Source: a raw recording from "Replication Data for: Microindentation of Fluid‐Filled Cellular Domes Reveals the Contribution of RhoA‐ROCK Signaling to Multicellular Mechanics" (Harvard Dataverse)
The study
The authors indent fluid-filled domes, places where a cultured cell monolayer lifts off the dish, with a micro-tensiometer to examine RhoA-ROCK control of multicellular mechanics. Cell type and species are not stated; a lab sheet suggests iPSC-derived choroid-plexus-like epithelium (inferred).

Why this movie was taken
It belongs to a confocal permeability assay with 4 kDa dextran, in which nine fields were each recorded twice at '0hr' and twice at '2hr' of Rho activation, with no untreated time-matched control. This is field 7, second '0hr' recording, begun 12 min after the first began. It is taken as baseline, but whether activator had just been added is not recorded. Live monolayer, top view. Grey is 488 nm-excited fluorescence, inferred to be dextran; darker areas then have less dye in the optical section. There is no cell label, domes are not annotated, and the bright specks are unidentified. One confocal plane, 4x/0.2 NA, field 3.1 mm wide; 4 frames, 78 s apart, 0 to 234 s. No stimulus is recorded during the movie; dextran and drug addition times are unknown. Contrast is fixed, set for this movie, with the brightest specks clipped.

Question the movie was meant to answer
How is the dextran signal distributed across this field at baseline, and does it change over about 4 min?

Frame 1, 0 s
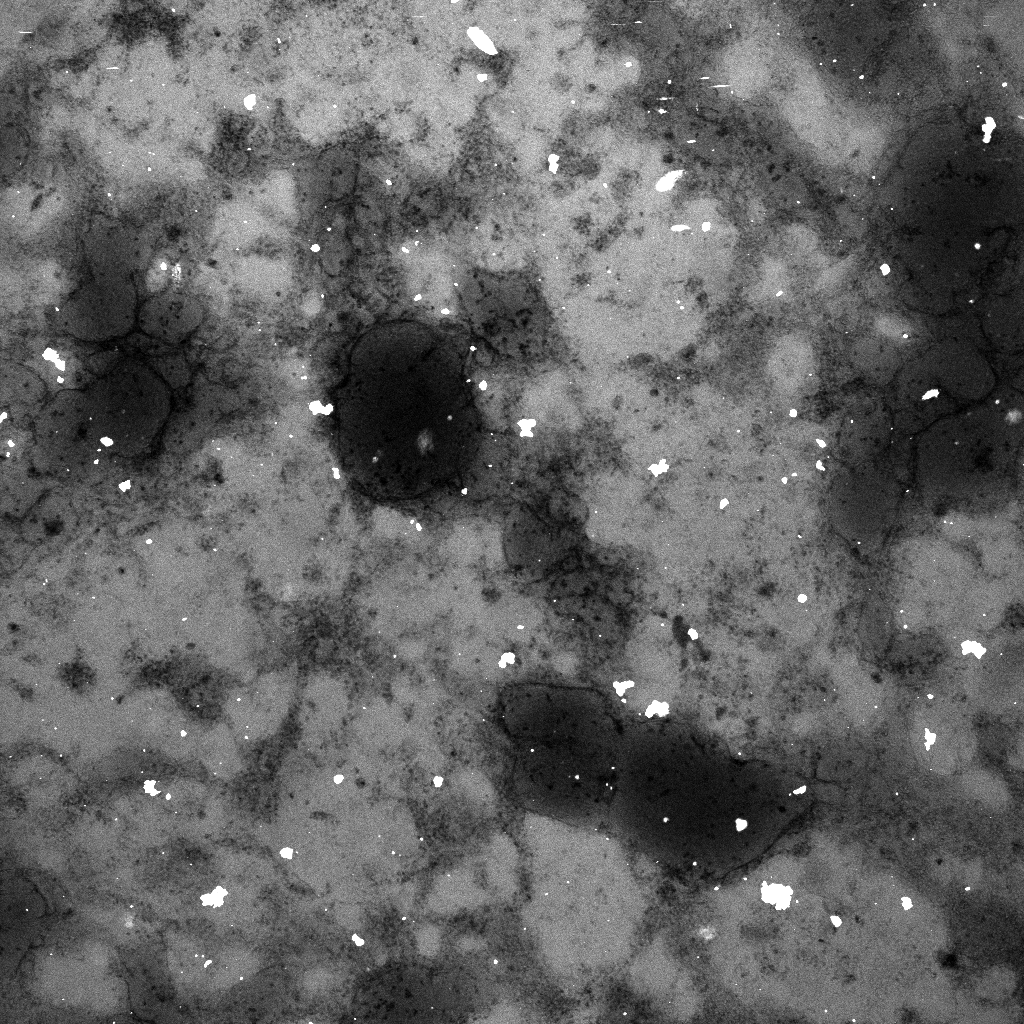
The system is a living epithelial sheet, probably choroid-plexus-like, whose cells seal to one another through tight junctions. In dome-forming epithelia generally, cells pump ions toward their basal side, water follows, and fluid trapped against the dish lifts the sheet into blisters. Native choroid plexus instead secretes across its apical face (PMC5508927), so domes under such a sheet would imply altered polarity or another fluid route. Wall tension, set partly by actomyosin, balances the fluid pressure. RhoA, acting through ROCK, raises myosin activity, which can tighten the sheet but also strain its junctions. The assay asks whether 4 kDa dextran, small enough to slip through leaky junctions, crosses the barrier, and this recording should supply the baseline.

At this moment dye is distributed very unevenly. Several rounded compartments hold little signal, including one about 0.45 by 0.55 mm near the centre and an adjoining pair below it. Their smooth, thinly outlined margins suggest intact domes excluding dextran from their lumens, with the outlines probably being cell walls or folds. The central dome darkens from roughly a quarter of the surrounding signal at its rim to about a tenth in its core, as a roof rising toward the middle would produce, although out-of-focus light at the rim would look similar. Other compartments are only partly dark, so they may be leakier, or shallower with more dye in the optical section. The brighter, mottled surroundings probably combine dye-rich medium with dye-excluding cells; some bright rounded patches could be dye-filled pockets. Thick tissue could also displace dye, and a single plane cannot separate these possibilities or measure permeability.

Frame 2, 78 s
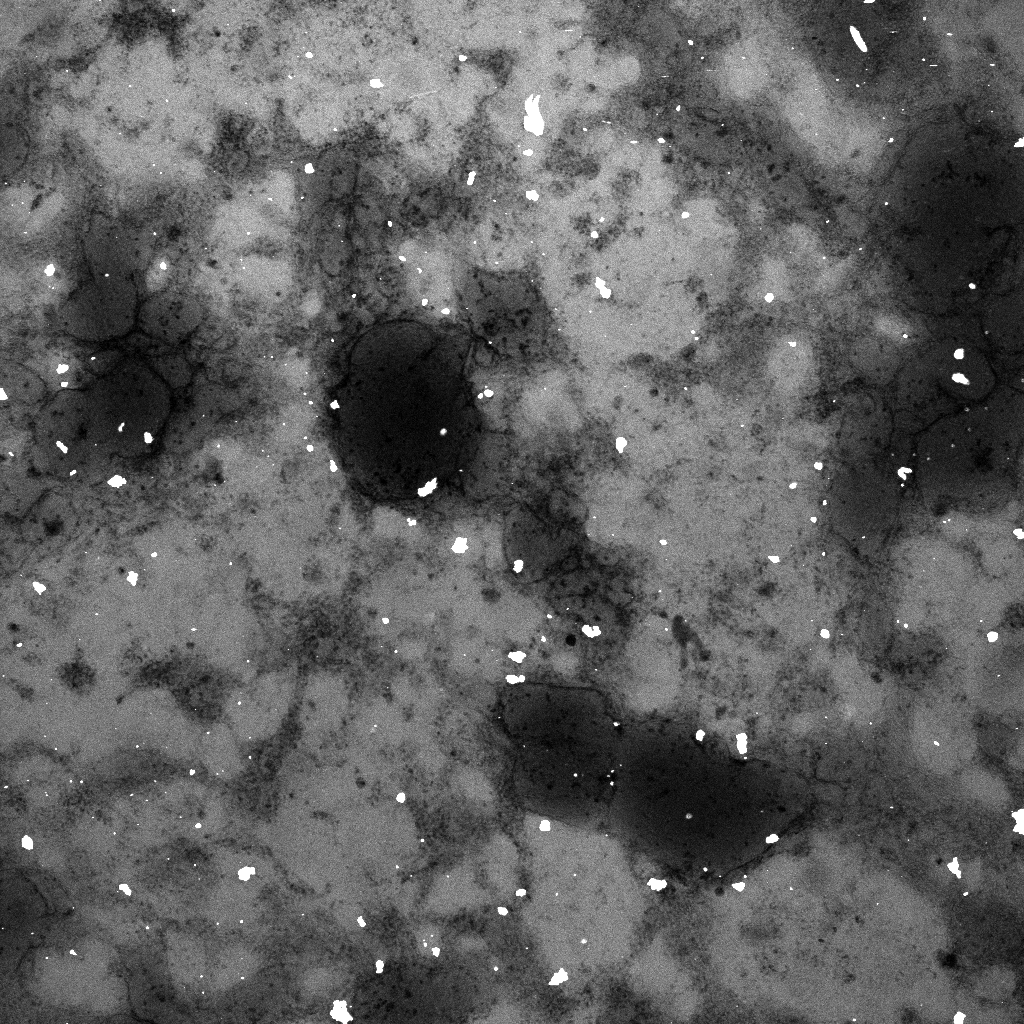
The sheet holds its dextran pattern over these 78 s. The central compartment and the adjoining pair below it stay dark, with outlines in the same places, so no dome visibly fills, collapses or grows. In free fluid, 4 kDa dextran would typically spread roughly 0.1–0.2 mm in this time. A lumen openly connected to dye-rich medium should therefore brighten, at least along its edge. Its persistent darkness favours a barrier, probably intact tight junctions, though slow leakage could be too small to see and dye-displacing tissue would look equally stable. The fine fold at the central dome's margin was already present at 0 s with the same contrast, partly covered by a bright particle, so the wall has not refolded.

The whole field dims by about 4%, rather more (6–8%) around and below the paired domes. The loss crosses tissue borders smoothly, so it probably reflects a shared bath or illumination change, not dye entering cells or lumens.

Most bright specks have changed position, including some lying over dark domes, while the dome margins stayed put. Those specks are probably loose particles drifting in the overlying medium rather than cells in the epithelium. A few that stayed, such as the cluster between the paired domes, may be stuck to it. Two round dark bodies, about 30–40 µm across, have also appeared near the pair; they are probably drifting cells or small clumps that exclude dye.

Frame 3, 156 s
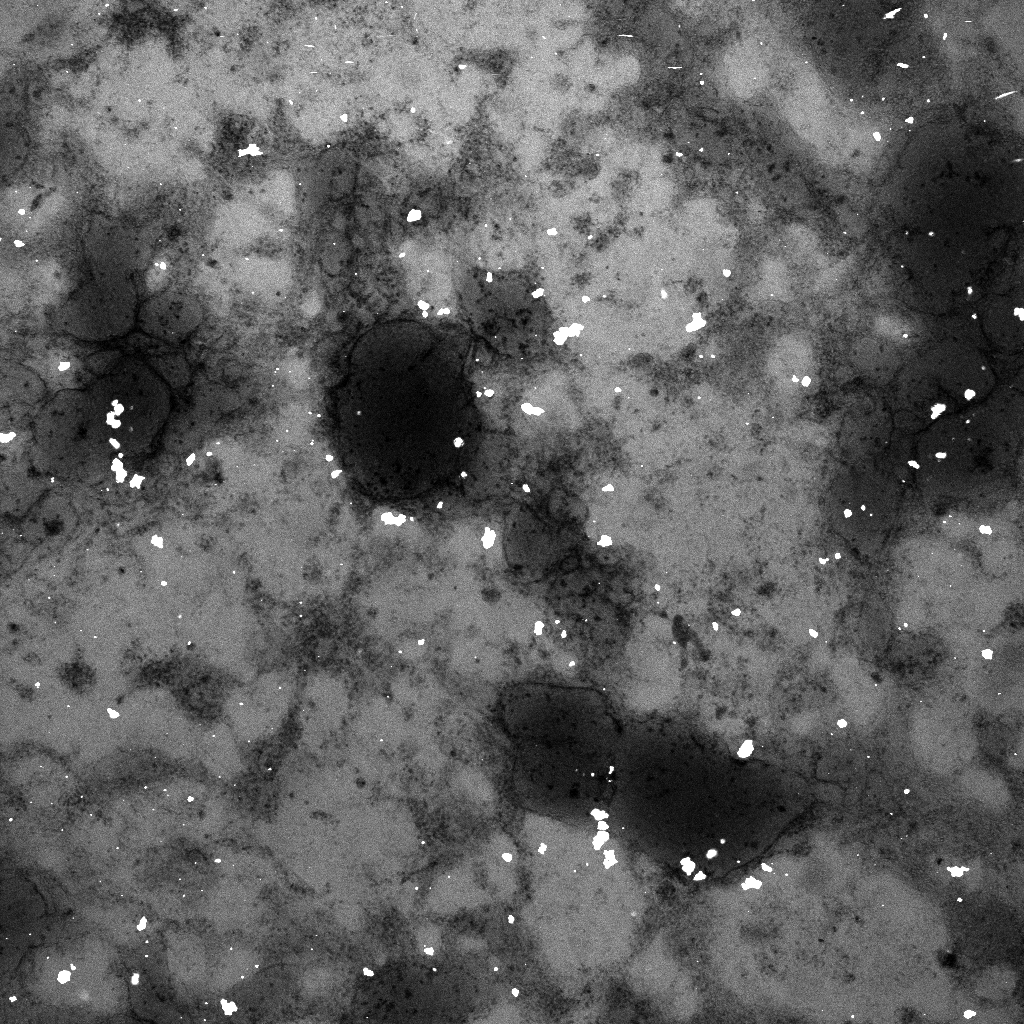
The sheet still maintains its dextran contrast. The central dome, the adjoining pair and the dome cluster on the far left stay dark inside unchanged outlines, with no visible inward front of dye. By 156 s, freely diffusing 4 kDa dextran would typically have spread about 0.2–0.3 mm, enough to reach the middle of the central lumen. That strengthens the case against a wide opening to dye-rich medium, but slow junctional leakage and dye-displacing tissue remain possible.

The partly dark compartments also hold their level, which argues against rapid filling. Shallow domes sharing the optical section with dye probably explain them, or leakage too slow to show here. The fold at the central dome's margin is unchanged, so its wall shows no progressive buckling. The field-wide dimming has nearly stopped, which would not suit steady loss of dye into the tissue.

The loose particles have rearranged again and larger clumps are more numerous, about 76 compared with 49 at the start, so material is probably settling or aggregating on the sheet. Clumps lie near the central and paired domes' margins more often than chance would place them, as they already did at 78 s. The dark body above the pair is gone and a fainter one now lies over the left member of the pair, probably drifting dye-excluding cells or debris.

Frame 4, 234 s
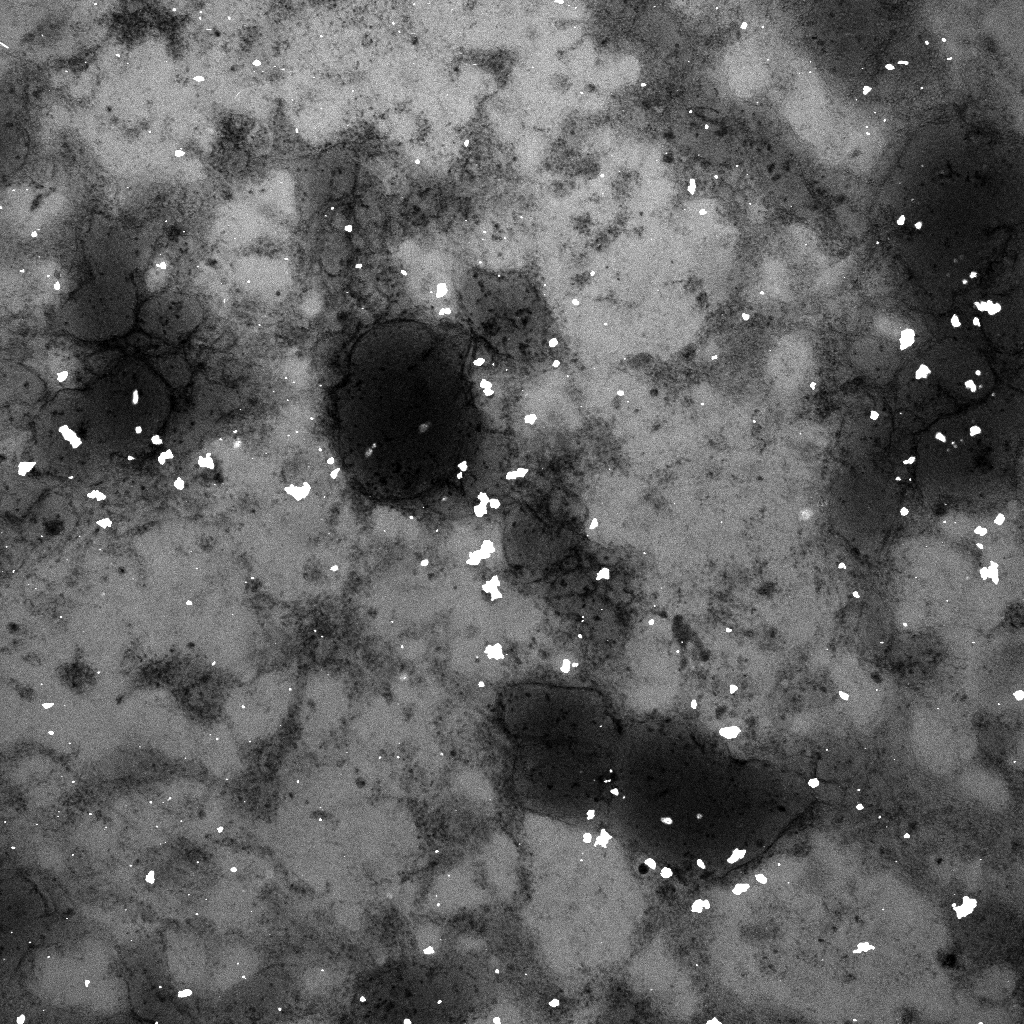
The sheet ends the recording with its dextran pattern essentially unchanged. The central dome, the adjoining pair and the far-left cluster remain dark inside the same margins, and the central dome's marginal fold has not lengthened, so the domes show neither filling nor wall failure over 234 s. Measured against their surroundings, the lumens have gained less than about 1% of the outside signal. That fits sealed junctions, but how tight depends on dome height, which is unknown. Primary mouse choroid plexus layers pass 3 kDa dextran at about 4 × 10⁻⁷ cm/s, and a poorly sealed line at about 1.5 × 10⁻⁵ cm/s (PMC4734852). A rounded dome 0.1 mm tall, averaging about half that depth, would gain roughly 2% in the first case and about half the outside level in the second. The domes therefore resemble the tight layer far more than the leaky one, provided the optical section really samples their lumens.

The loose particles have moved again and larger clumps now number about 90. Two faint, blurred particles lie over the central dome, as one did at 0 s. They are probably out of focus, perhaps above its raised roof, though similar faint ones occur elsewhere. Another round dark body has appeared at the right-hand paired dome's margin.

This field therefore gives a stable, patchy short-term baseline. It cannot show whether Rho activator was already present or whether dextran distribution shifts over hours.

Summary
The system is a living epithelial sheet, inferred to be choroid-plexus-like. In dome-forming epithelia generally, ion pumping draws water beneath the cells, and tight junctions hold it there under a stretched roof. RhoA-ROCK-driven myosin contraction can tension that roof and strain its junctions.

At 0 s the sheet already divides the inferred dextran signal unevenly: the central compartment, the adjoining pair below it and several side clusters are dark, beside dye-rich surroundings. From 78 to 234 s these compartments keep their darkness and outlines. None visibly fills, collapses or grows, and the fold beside the central dome is unchanged throughout. The whole field dims by about 4% in the first 78 s and then holds. Loose particles rearrange in every frame and larger clumps increase from about 49 to 90.

Free dextran could cross much of a dome radius within this time, so stable darkness argues against a wide opening to dye-rich medium. Sealed junctions probably explain it, but slow leakage and dye-displacing tissue remain possible.

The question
The movie answers this partly. All four frames show a patchy distribution: dark rounded compartments, partly dark ones and brighter, mottled surroundings. The pattern does not change over 4 min: the darkest areas carry 20.3% of the signal of the bright areas at 0 s and 20.5% at 234 s, and individual lumens gain less than about 1% of the outside signal. The early dimming is a change in overall level, seen also in two other fields of the same recording round, so it probably has a shared bath or instrument cause.

The movie does not establish permeability, because one plane cannot separate dye exclusion from dome height or tissue thickness. Slow entry is not excluded: in 9 min first-round recordings of two other fields, dark areas gained about one percentage point relative to bright ones. Nor can this movie confirm an untreated baseline, since dextran and activator addition times are unknown.

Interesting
1. Several dome outlines are darker than the lumens they enclose, especially in the far-left cluster. The lumens may already hold some dextran, or out-of-focus light may brighten them. The contrast is clear; its cause is uncertain. Optical sections at higher numerical aperture, with a dye-free control, could decide.

2. Larger particle clumps lie along the margins of the central and paired domes about three times as often as their area predicts, at 0 s and in every later frame. Raised roofs may shed settling particles into surrounding grooves, or local flow or adhesion may gather them. Confidence is moderate for the grouping, because clumps are not independent, and low for its cause. Particle tracking with z-stacks and a membrane label would test this.

3. Larger clumps nearly double within 234 s. They also rise in two other second-round fields, but stay flat in two first-round fields and in one field about 3 h later. Something may have stirred or entered the bath shortly before this round, possibly an addition of liquid, which would matter for calling it a baseline. The rise is clear; the cause is a guess, because the fields compared differ. The addition log, or all rounds of one field, would decide.

